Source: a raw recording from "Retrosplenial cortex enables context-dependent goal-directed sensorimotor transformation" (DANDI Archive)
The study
Thirsty head-fixed mice learn to lick for water within 1 s of a 3 ms whisker deflection, rewarded in only one of two background noises, which alternate every 20 trials. Licking after a 10 ms tone is always rewarded. The authors image the left dorsal cortex to ask how context changes the flow of activity from sensation to movement.

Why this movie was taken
It is one of many sessions, a calcium-insensitive control. Awake female C57BL/6 mouse PB194 carries GFP (line inferred), so brightness changes reflect blood, movement or stray light, not calcium. One panel shows widefield dF/F through the skull, -2% black to +4% white, relative to each pixel's 25th percentile. Anterior is right, lateral up, midline along the bottom; the top right corner is outside the brain and can flicker. Fifteen raw frames are averaged per frame (0.15 s) over 29.85 s, smoothed and enlarged 2x; stated pixel size 27.8 µm. Single cells are not resolved; no haemodynamic, motion or bleaching correction was applied here. Brown noise (whisker rewarded): whisker deflection 2.9 s, first lick about 3.3 s, water; no-stimulus trial 15.1 s, no lick response; tone 28.0 s, first lick about 28.5 s, water. Other movements are not listed.

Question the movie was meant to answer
What brightness changes, if any, appear around stimuli and licking without a calcium indicator, where and when?

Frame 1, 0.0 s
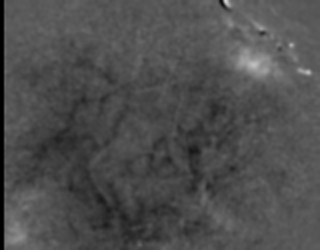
The left dorsal cortex of an awake mouse is seen through the skull, from visual areas at the back through whisker somatosensory cortex to frontal motor areas. In a working cortex, a whisker deflection excites barrel cortex within tens of milliseconds, and activity then reaches motor areas that drive licking. GFP cannot report those calcium signals. It gives a fairly steady glow that haemoglobin absorbs, so dilating arterioles and extra blood should dim the tissue, and less blood should brighten it. Elsewhere, such neurovascular responses start after roughly half a second and last for seconds, while movement can change brightness at once. The session therefore tests what whisker input, licking and arousal do to the signal without an indicator.

Now, almost 3 s before the deflection, much of the cortex sits near or slightly below its own low baseline. Branching, vessel-like dark bands run through posterior cortex and a mottled medial-central region, suggesting somewhat raised blood volume there. Thin light lines beside them trace probable surface vessels, whose calibre or position differs slightly from baseline. An anterolateral patch is brighter, by a few percent; lower blood volume could explain it, but beside the brain's edge, movement or stray light is equally plausible. Thus the cortex is already uneven before any stimulus.

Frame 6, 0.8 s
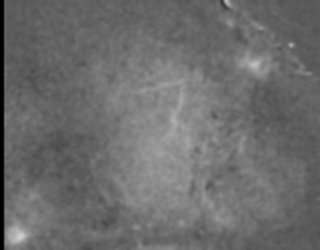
The central cortex is probably losing blood volume, so haemoglobin hides less of the steady GFP glow. A broad territory that includes the probable somatosensory cortex climbs from slightly below its baseline to roughly 1% above it. The rise is gradual, mostly after 0.3 s, and the mottled, vessel-like dark bands fade along with it. An angled pair of thin lines, probably surface vessels, brightens too, as expected if they narrow and uncover fluorescent tissue, although a slight shift in their position could do the same. Posterior cortex recovers less and later, so the change is regional.

No listed stimulus has occurred, and the deflection is still 2 s away. This is therefore an ongoing fluctuation: perhaps spontaneous vasomotion, or arterioles relaxing back after earlier activity or an unlisted movement. The smooth climb argues against a single jerk. The anterolateral patch hardly changes, while the posteromedial corner flickers from frame to frame, suggesting that different processes act there.

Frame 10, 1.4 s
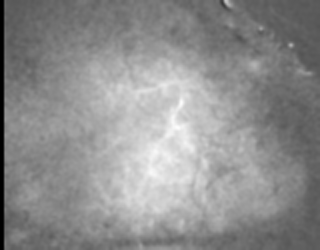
The central cortex keeps losing blood volume, probably because its supplying arterioles are constricting. GFP brightness there climbs in every frame, from about 1% to nearly 3% above baseline, and the rise spreads into posterior and frontomedial cortex, which reach roughly 1–2%. The strongest brightening follows a vessel tree: the line seen earlier intensifies and then, after about 1.2 s, medial branches appear, merging with the bright tissue. Brightening along whole branches without matching dark edges favours vessel narrowing over the small positional shift considered earlier. The tree's medial course suggests a middle cerebral artery branch, though the movie cannot prove that it is arterial.

The strip by the midline stays dark, while the anterolateral patch and posteromedial corner fade as the cortex brightens, so these probably have other causes. The deflection is still 1.5 s away: an unprompted vascular swing can produce a signal of several percent without a calcium indicator.

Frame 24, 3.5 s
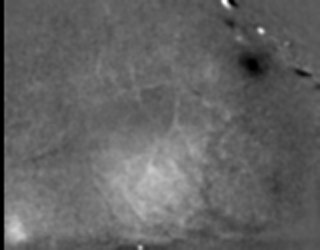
Blood volume probably returns to lateral and posterior cortex before any stimulus. From 1.4 to 2.1 s, GFP brightness there falls towards baseline and the lateral vessel branches fade, as expected if they widen again. Medial-central cortex stays bright and its branches sharpen at 2.4–2.7 s, so vascular tone is recovering unevenly. The posteromedial corner darkens gradually from about 2.2 s, before the deflection.

After the deflection, change becomes abrupt. Little happens by 3.0 s, but within the next 0.15 s, before or at the first lick, the corner jumps from -1% to nearly 4%, the anterolateral patch turns dark, and retrosplenial and frontomedial cortex brighten by about 1.3%, together with vessels running to the midline. Whisker S1 gains only 0.4%. This is too fast for ordinary neurovascular coupling. The deflection probably triggers a movement that shifts tissue or light and perhaps empties midline veins: in another session of this mouse a similar flip follows a deflection without a lick response, and in other mice locomotion quickly lowers haemoglobin in veins draining towards the sagittal sinus (PMC11931294). One trial cannot exclude chance.

By 3.5 s the anterolateral spot is darker, the corner has partly faded, and medial and frontal cortex have dimmed. Fine vessel lines stand out, consistent with slight brain displacement. No distinct focus appears in the probable barrel cortex.

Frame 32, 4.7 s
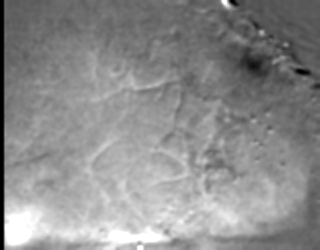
The brain probably shifts beneath the skull while the mouse licks and takes its water, and a broader, slower brightening follows. Until 3.9 s the medial-central patch simply fades, consistent with blood returning there. By 4.1 s the pattern has changed abruptly: frontomedial cortex rises above baseline, looping vessels appear, and the midline strip and posteromedial corner brighten. From 4.2 to 4.7 s lateral vessels and fine frontal specks sharpen into adjacent bright and dark edges, and a branch that was bright at 3.5 s gains a dark side. Such pairs favour displacement or a focus change over vessel narrowing alone.

Much of the cortex meanwhile climbs to roughly 1–2%, while the corner and part of the midline reach the 4% ceiling. Functional hyperaemia should dim GFP, so this widespread rise is not the expected early dilation; arousal-related constriction or altered light is possible. Without calcium sensitivity, frontal brightening here could pass for lick-related motor activity. Barrel cortex still shows no separate focus.

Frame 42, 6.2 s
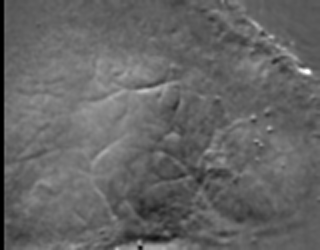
Veins near the midline probably lose blood first, and blood then probably fills medial-central cortex about 2.5 s after the deflection. By 5.0–5.1 s the anterolateral dark spot and most paired edges vanish, as if the brain returns near its reference position. A broad brightening then peaks at 5.25 s, reaching about 2–2.7% laterally and 3–3.5% medially. In that moment the oblique frontomedial vessel, posterior vessels running to the midline, the midline strip and the posteromedial corner all light up. Whole vessels brightening without dark partners fit emptying veins, although altered light could contribute.

Medial-central cortex dims progressively from 5.4 s to near baseline by 6.2 s, with its most medial part below it. Frontomedial cortex darkens too, while posterior and lateral cortex dim less. This gradual course fits hyperaemia after licking or whisker input, but the darkening lacks a barrel-cortex focus and resembles the mottled pattern seen before any stimulus, so recurring vasomotion remains equally possible.

From 5.4 s paired edges reappear, and the lateral brain margin turns from dark to bright, suggesting a shift in a different direction. In a calcium recording, the medial dimming could pass for suppression.

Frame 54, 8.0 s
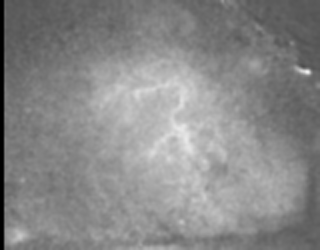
Arterioles feeding central cortex probably constrict again, expelling blood and uncovering GFP light. First, the brain settles: paired vessel edges largely vanish by 6.5 s, yet a dark medial patch with branching bands persists and extends posteriorly until 7.0 s. Its survival after the movement subsides strengthens the raised-blood-volume reading. From 7.4 s, brightness climbs first in central cortex, then spreads medially and into frontal cortex, reaching about 2–2.5% by 8.0 s, while posterior cortex lags near 1%. The lateral vessel and its medial branches light up along their length without dark partners, as narrowing arteries should.

This closely repeats the prestimulus swing, although the anterolateral patch brightens slightly with the cortex this time. With the peaks near 1.4 and 5.2 s, it makes three bright phases roughly 3–4 s apart. Spontaneous vasomotion could produce them, although three cycles cannot establish a rhythm; constriction after lick- or whisker-evoked hyperaemia is also possible. About 5 s after the deflection, this calcium-free rise could pass for late, widespread activity.

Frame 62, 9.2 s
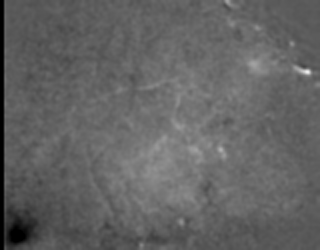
Blood probably refills lateral and posterior cortex, ending the bright phase, while the brain also moves slightly. GFP brightness in central cortex falls from roughly 2% to 1.2% between 8.1 and 8.4 s, and lateral and posterior cortex are near baseline by 8.7 s. Frontal cortex fades later, and a faint medial-central patch remains at 9.2 s. The lateral-before-medial recovery resembles the earlier prestimulus swing, supporting a recurring vascular process.

The drop is quick, however, and coincides with signs of displacement. From 8.1 to 8.7 s an oblique anterolateral branch sharpens as the lateral vessel fades, while a paired bright and dark speck appears at the brain's edge. By 9.0 s the speck is gone, and by 9.2 s thin segments of the old vessel return. This weakens the previous reading that vessel brightening was purely narrowing. The posteromedial corner swings from bright at 8.6 s to black at 9.2 s, too large and local for ordinary hyperaemia; shifting tissue or light, or refilling of a large vein, is likelier. No listed stimulus accompanies any of this.

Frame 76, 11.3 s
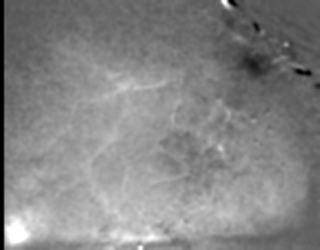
The mouse probably moves between 9.4 and 9.9 s, and a broad loss of cortical blood volume probably follows. The posteromedial corner has gone from black to white, the anterolateral patch turns dark and the midline strip brightens slightly: nearly the pattern seen around the whisker deflection, but with no listed stimulus. The pattern therefore does not require whisker input, although a deflection may trigger the same movement.

Central-lateral cortex dims to slightly below baseline by 10.2 s. Brightness then climbs through frontomedial cortex and spreads laterally and posteriorly, reaching roughly 1–2% by 11.3 s, and more in retrosplenial cortex. The posterior vessel tree brightens along its branches with few dark partners, favouring constriction, perhaps arousal-driven, while the anterolateral margin stays displaced. A medial-central patch darkens against this rise after 10.9 s, possibly as blood begins to refill it locally.

Broad bright phases near 1.4, 5.2, 8.0 and now 11.3 s are roughly 3–4 s apart; vasomotion, recurrent movement or arousal may pace them.

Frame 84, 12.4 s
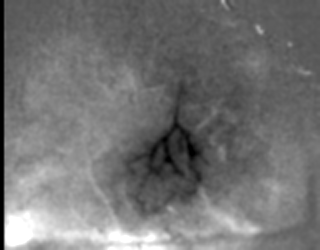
Arterioles supplying medial-central cortex are probably dilating, bringing in blood that hides the GFP glow, while veins near the midline probably empty. The faint patch of 11.3 s becomes a forked vessel tree by 11.8 s, holds until 12.0 s, then deepens and spreads medially; by 12.4 s its branches reach the -2% floor and the tissue between them dims. The branches turn darker than their surroundings about 0.5 s before the lateral stem, perhaps as dilation travels upstream. A stem entering laterally and fanning toward the midline suggests a middle cerebral artery branch.

Meanwhile the posteromedial corner and parts of the midline strip reach the 4% ceiling, and the oblique vessel brightens with them. In other mice, locomotion lowers haemoglobin in veins draining to the sagittal sinus before arterial blood volume rises (PMC11931294), which fits this pairing.

Vessel edges at the brain margin sharpen at 11.7 and 12.3 s, so movement recurs, but the tree is darkest after they soften, which rules against displacement alone. The posterior tree stays bright until 12.3 s, so vascular tone is regionally opposed.

This begins about 1.5–2 s after the probable movement at 9.4–9.9 s. In other mice, locomotion dilates arteries of limb somatosensory cortex (PMC7556878), a plausible match here. In a calcium recording, this could pass for local suppression, without any listed stimulus.

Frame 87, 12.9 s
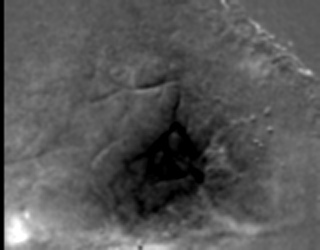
Hyperaemia in medial-central cortex keeps growing, probably because dilating arterioles are now filling the smaller vessels they feed. The forked branches thicken by 12.6 s, then much of the tissue between them also falls to the -2% floor, leaving small lighter islands, while the dimming spreads medially and posteriorly. Because the floor hides the true depth, branch width here cannot measure vessel diameter. About 3 s after the probable movement at 9.4–9.9 s, this course still fits a delayed vascular response, although no neural cause is visible.

A faster event is superimposed between 12.6 and 12.8 s. Bright posterior vessels largely vanish, the midline strip and posterior cortex dim abruptly, and paired edges appear along a lateral vessel and the brain margin, with specks in frontal cortex. The brain has probably shifted again. Movement may exaggerate the spread, but the tree was already deepening beforehand and stays in place. This haemodynamic signal would contaminate the baseline of the no-stimulus trial, 2 s ahead.

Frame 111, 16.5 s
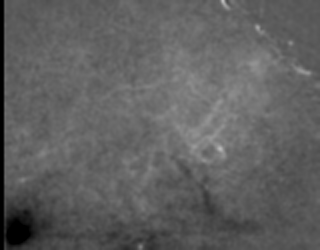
Hyperaemia in medial-central cortex peaks at about 13.0 s, and arterioles then probably constrict back, ending it before the no-stimulus trial. As the tree reaches its darkest extent, the posteromedial corner, midline strip and oblique vessel fall abruptly from bright to near or below baseline, possibly as blood refills midline veins. The forked branches leave the floor by about 13.2 s and are largely gone by 14.1 s, while a diffuse dark patch between them lingers until about 14.7 s. Feeding vessels recovering before the tissue fits arterioles closing first and small vessels emptying later. Paired edges on the cortical vessels fade too, so the brain also settles.

Around 15.1 s, with no stimulus or lick response, most cortex stays within about 1% of baseline, flatter than around the whisker trial. Yet at 15.0 s paired edges briefly return, so the brain shifts for a moment, and the posteromedial corner flips from bright to dark by 15.2 s, again without a stimulus.

By 16.5 s central cortex brightens slightly, probably losing blood again, while the oblique vessel darkens toward the midline. This line was bright at 14.1 s, when the midline strip and corner were bright, and is dark now with them. They may share venous drainage into the dural sinuses, an alternative to the tissue or light shift proposed earlier.

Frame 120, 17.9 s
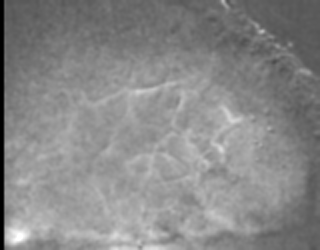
The mouse probably moves again, and blood then probably leaves veins and wider cortex, with no listed stimulus. By 17.0 s the dark posteromedial corner and midline strip return to near baseline. From 17.1 s the corner brightens while the anterolateral patch darkens, and by 17.4 s paired edges line the lateral vessels, indicating brain displacement. This repeats the sequence seen around the whisker deflection and at 9.4–9.9 s, so no stimulus is needed to produce it.

At 17.7 s the oblique vessel that was dark at 16.5 s lights up with the midline strip and corner, while frontal cortex brightens. Their shared reversal strengthens the venous-drainage idea: these vessels may hold less blood as body movement changes venous pressure, and locomotion in other mice does lower haemoglobin in sagittal draining veins (PMC11931294), although shifting light could mimic this.

By 17.9 s much of the cortex reaches about 1.5–2%, and vessel branches are mostly bright without dark partners. Constriction fits, but most of the central rise takes about 0.3 s, fast for arterioles alone, so venous emptying or altered light probably contributes.

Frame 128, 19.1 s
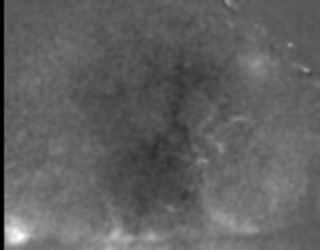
Hyperaemia probably returns to medial-central cortex, 1–2 s after the probable movement near 17.1–17.4 s and without any listed stimulus. Central cortex peaks at about 2.5–3% just after 18.0 s. Medial-central tissue then dims from 18.3 s, and by 18.6 s the forked vessels seen at 12.4 s turn from bright to dark. By 19.1 s the dimming is deeper and has spread laterally and posteriorly. The stem and its nearest branches darken within about 0.3 s of each other, before the finer branches, so this episode gives no clear sign of dilation spreading upstream. Displacement is a poor explanation because paired edges at the brain margin fade meanwhile. Frontal cortex stays brighter beyond a sharp border, perhaps between arterial territories. The similar delay at 12.4 s supports a movement-linked neurovascular response.

The posteromedial corner, midline strip and oblique vessel darken together from 18.0 s, as central cortex nears its peak, and all are brighter again by 18.6 s. This opposition argues against my suggestion that venous emptying drove the central rise at 17.9 s.

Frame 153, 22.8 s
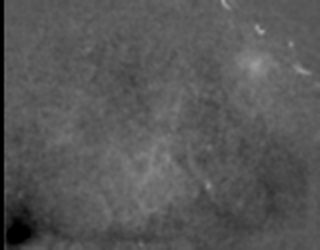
Medial-central hyperaemia ends early, probably as arterioles constrict and blood leaves. The dark forked vessels lose contrast by 19.6 s, and by 20.3–20.5 s most of the cortex has risen to roughly 1–1.5%. The brain margin shows little displacement during this rise, so arousal-related constriction or altered light fits better than movement. This bright phase comes only about 2 s after the previous peak, so my suggested 3–4 s pacing does not hold.

The mouse then probably moves. Between 20.5 and 20.7 s the whole cortex dims by about 0.7–1%, the posteromedial corner turns black, and paired edges soon line the lateral vessels. The anterolateral patch turns dark only at 21.0 s. By 21.1 s the corner is white and the oblique vessel and midline strip bright, but by 21.6 s all three have darkened again. Such rapid reversals fit a shift, perhaps with venous blood sloshing, not arteriolar tone. The anterolateral patch is bright again by 21.6 s, yet frontal cortex stays dimmer and medial-central tissue and its stem stay brighter, reversing the 19.1 s pattern. Blood volume has probably fallen medially and risen frontally.

The contrast weakens by 22.2 s and partly returns by 22.8 s, when the corner, lighter for a while, is black again. There is no listed stimulus.

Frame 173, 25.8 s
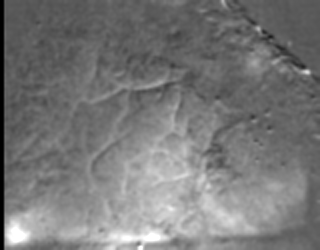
Arterioles feeding medial-central cortex probably constrict further. From 23.3 to 24.8 s the forked tree and surrounding tissue brighten gradually from about 1% to nearly 2%, while frontal cortex stays darker. The branches are bright without dark partners, and displacement is slight until the end. The same territory that filled with blood at 12.4 and 19.1 s now seems to empty, supporting local control of vascular tone. By 24.6 s the oblique vessel, midline strip and posteromedial corner are dark together, as if midline veins hold more blood.

The mouse then probably moves from about 24.8 s, with no listed stimulus and before the tone at 28.0 s. The posteromedial corner, black until 24.6 s, is bright by 24.9 s and white by 25.2 s. The anterolateral patch turns dark over the same frames, and lateral cortex dims. Paired edges along vessels and specks in frontal cortex indicate that the brain shifts. The medial-central patch persists, so it is not made by this shift. The oblique vessel brightens only by 25.6–25.8 s, well after the corner, so the two are not one source.

By 25.8 s frontomedial cortex brightens within about 0.4 s, too quickly for constriction alone; altered light, displacement or venous emptying probably contributes. With a calcium indicator, this could pass for motor preparation.

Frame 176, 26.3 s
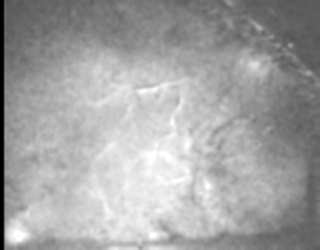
Blood volume probably falls across central and posterior cortex just after the movement, while the brain settles back. Between 25.8 and 26.1 s, GFP brightness in lateral-central cortex climbs from about 0.5% to 2.5%, then more slowly to nearly 3% by 26.3 s; medial-central tissue reaches roughly 3.5%. The paired edges largely vanish, yet the lateral stem and forked tree brighten along their length, so narrowing vessels explain them better than displacement. Frontal cortex rises less, again suggesting regional control of vascular tone.

Most of the rise takes about 0.3 s, as at 17.9 s. Arousal-driven constriction could contribute, but this speed suggests that tissue returning to position or focus adds to it.

The posteromedial corner, midline strip and oblique vessel dip together at 26.1 s, as they did at 18.0 s, but stay above baseline and rebound within 0.15 s. A shared brief change in venous blood or in light would fit both the dip and the rebound. The tone is still 1.7 s away, so in a calcium recording this rise could pass for anticipation.

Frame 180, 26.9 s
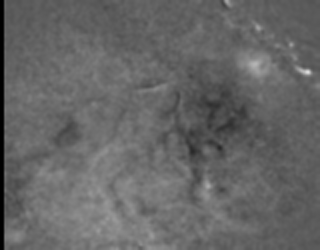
Blood is probably returning to central cortex, starting where it borders frontal cortex, about 1–1.5 s after the probable movement. From 26.3 to 26.7 s, GFP brightness in central cortex falls steadily from nearly 3% to about 1.5%. Bright medial lines stay visible, while a small branching network in front of them darkens and the forked tree begins to look darker than the tissue beside it. By 26.9 s the network and the tissue around it are below baseline, and a lateral branch that was bright has darkened. A separate dark spot, visible at 26.7 s, deepens in posterior cortex. The delay fits the movement-linked hyperaemia suggested earlier, but this focus lies further forward, so dilation does not always begin in the same vessels.

The final drop, about 1% across most of the cortex in 0.15 s, is too fast for arterioles alone. The paired edges on the lateral vessels at 26.6–26.7 s suggest a brain shift, so movement or altered light probably adds to it. The tone is still 1.1 s away and will meet a falling, uneven baseline.

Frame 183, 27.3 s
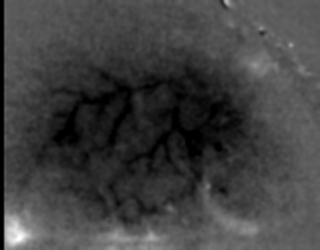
Arterioles across central and posterior cortex probably dilate in a wave, filling the cortex with blood 0.7 s before the tone. The frontal-border network darkens first, then the forked medial branches stand out at 27.0 s. By 27.2 s the dark posterior spot connects through its own branches to the lateral stem, and by 27.3 s both trees reach the floor. In the medial tree, branches gain dark contrast slightly before the stem, as if dilation travels upstream; in other awake mice, dilation spreads up pial arteries at about 1 mm/s (PMC7481125). The posterior tree shows no clear order. The lateral stem loses its bright edge, and frontal cortex falls only about 1%, which argues against displacement or a global light change.

Tissue between the vessels falls by about 2% in 0.45 s, fast for arterioles, so slight movement, seen at the brain margin, may add. The timing, 1.5–2 s after the probable movement, again fits movement-linked hyperaemia.

The posteromedial corner, midline strip and oblique vessel brighten together at 27.0 s, partly reviving the shared venous explanation; arterial filling might displace venous blood. In a calcium recording, this could pass for pre-tone suppression.

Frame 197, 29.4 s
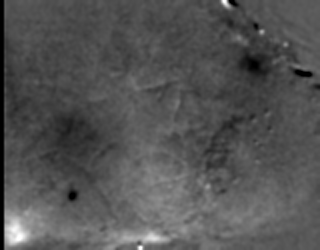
Hyperaemia peaks before the tone as blood fills the tissue between the vessels: by 27.6 s a large core of lateral-central and posterior cortex is at the floor, the rest of central cortex is near -1.5%, and the vessel trees are largely hidden. Blood volume then falls unevenly. By 28.1 s medial-central cortex has recovered to about -0.6%, while posterior cortex stays at the floor until about 29.0 s. A posterior vessel running toward the midline, partly bright at 27.3 s, is dark and sharp by 28.4 s; this delay could be a vein filling downstream.

By 28.2 s, within about 0.2 s of the tone and before the listed first lick, the anterolateral patch turns dark, and edges sharpen at the brain margin. The tone has probably triggered movement, as the whisker deflection seemed to. Cortex dims broadly at 28.7 s, then rises by 29.1 s, too fast for arterioles alone. Frontomedial brightening about 0.6 s after the lick resembles 4.1 s, suggesting a lick-linked artefact that could mimic motor activity.

From 28.8 s a compact, sharply bounded dark spot, roughly 0.3 mm across, stands out in posteromedial cortex and persists as its surroundings recover. It follows no vessel, so its cause is unknown: a very local blood accumulation or something on the skull are both possible.

The posteromedial corner stays bright through most of this recovery, weakening my suggestion that arterial filling displaces its blood.

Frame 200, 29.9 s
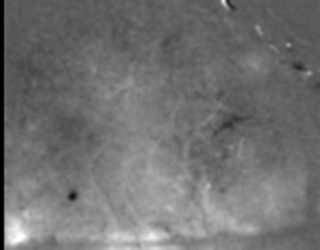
The brain probably settles back towards its reference position about 1.4 s after the first lick, while posterior blood volume keeps falling. The dark posterior patch lightens over the whole interval, as expected if the last of the pre-tone hyperaemia drains, and central cortex reaches roughly 0.5–1.5%. The anterolateral spot fades from 29.5 s and is slightly bright by 29.9 s. Edges on the lateral vessels sharpen until 29.7 s, then largely vanish with the frontal specks within 0.15 s, a pace that fits tissue movement rather than vascular tone.

One narrow dark branch at the frontal border outlasts this return, so it probably holds extra blood, as this network did at 26.9 s. The compact dark spot in posteromedial cortex also remains, about 2% darker than its surroundings and almost unmoved as the brain settles, so it is neither an edge effect nor part of the draining patch. Whether licking or the tone drives either cannot be judged, because the recording ends before a delayed response could develop.

Across the movie, GFP changes of several percent recur with and without listed stimuli. Fast ones accompany apparent movement, including flips that follow both the deflection and the tone before the first lick; slower ones follow vessel trees, and none forms a clear barrel-cortex focus. Two rewarded trials cannot establish which changes are time-locked.

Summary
The GFP in this cortex glows steadily, so its brightness follows the blood that absorbs the light and any movement of the brain under the skull. Central cortex repeatedly brightened by 1–3.5%, probably as vessels narrowed (near 1.4, 5.2, 8.0, 12.0, 18.1, 20.4 and 26.3 s), at irregular intervals. Between these phases it dimmed, probably as arterioles dilated. The strongest local dimming filled a forked medial-central tree at 12.4–13.0 s, returned more weakly at 19.1 s, and a larger one spread across central and posterior cortex at 27.0–27.6 s, before the tone. These three episodes began about 1–2 s after apparent movements, which fits delayed neurovascular coupling, although neither neural activity nor behaviour was recorded here. Faster changes were superimposed: paired vessel edges, a darkening anterolateral patch and a brightening posteromedial corner, as after the deflection, at 9.4–9.9 s, at 17.1–17.4 s and at 24.8 s. The midline strip and an oblique frontomedial vessel often brightened together, probably as veins emptied (5.2, 11.8–12.6 and 17.7 s). From 28.8 s a compact dark spot of unknown cause persisted in posteromedial cortex. At 29.9 s the brain had nearly settled while posterior blood volume was still recovering.

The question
Partly answered. Without a calcium indicator, the signal still changes by several percent, clipping at both display limits. About 0.25 s after the deflection, before or at the first lick, the anterolateral patch and posteromedial corner flip and medial cortex brightens by about 1.3%. The patch flips again within about 0.2 s of the tone, before that lick. In another session of this mouse the patch and corner flip as quickly after a deflection without a lick response and after a tone, so a stimulus-triggered movement is likely. After the first lick, frontomedial cortex brightens at 4.1 s, the broad brightening peaks at 5.25 s (2–3.5%), and medial-central cortex dims by 6.2 s. After the tone lick, frontomedial cortex brightens again at 29.1 s. No distinct barrel-cortex focus appears, although 0.15 s averaging and only one deflection limit this. Cortex is flatter around 15.1 s, yet comparable or larger changes occur without listed stimuli (12.9, 25.8 s). One whisker trial and one tone trial cannot show time-locking, and the recording ends too soon for slow post-tone effects.

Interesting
1. Branch-first dilation. In the medial tree, branches darken about 0.5 s before their lateral stem near 11.4–11.9 s, and slightly before it at 26.7–27.2 s, which may reflect dilation conducted upstream along vessel walls (about 1 mm/s in other awake mice, PMC7481125). The 18.6 s episode and the posterior tree do not show this order. Confidence is low to moderate, since movement overlaps. Two-photon diameter measurements along the tree, or two-wavelength reflectance imaging, could test it.

2. Regional vascular opposition. Medial-central and frontal cortex take opposite states at 19.1 s and reverse by 21.6 s, perhaps because separate arterial territories follow different local activity. Confidence is moderate. Haemoglobin imaging with limb and face video, and arterial mapping by dye, would show whether the border is vascular or functional.

3. Midline veins. The midline strip and oblique vessel rise and fall together through much of the movie (correlation about 0.8), brightest just before and during the 12.4 s hyperaemia. Locomotion in other mice lowers haemoglobin in sagittal draining veins before arterial blood volume rises (PMC11931294), so these veins may be emptying as the mouse moves. Confidence is moderate for these two and low for the posteromedial corner, which also switches alone; light or tissue shifts could mimic all of it. Reflectance imaging at a haemoglobin-isosbestic wavelength, with respiration and body-movement recording, could separate these causes.

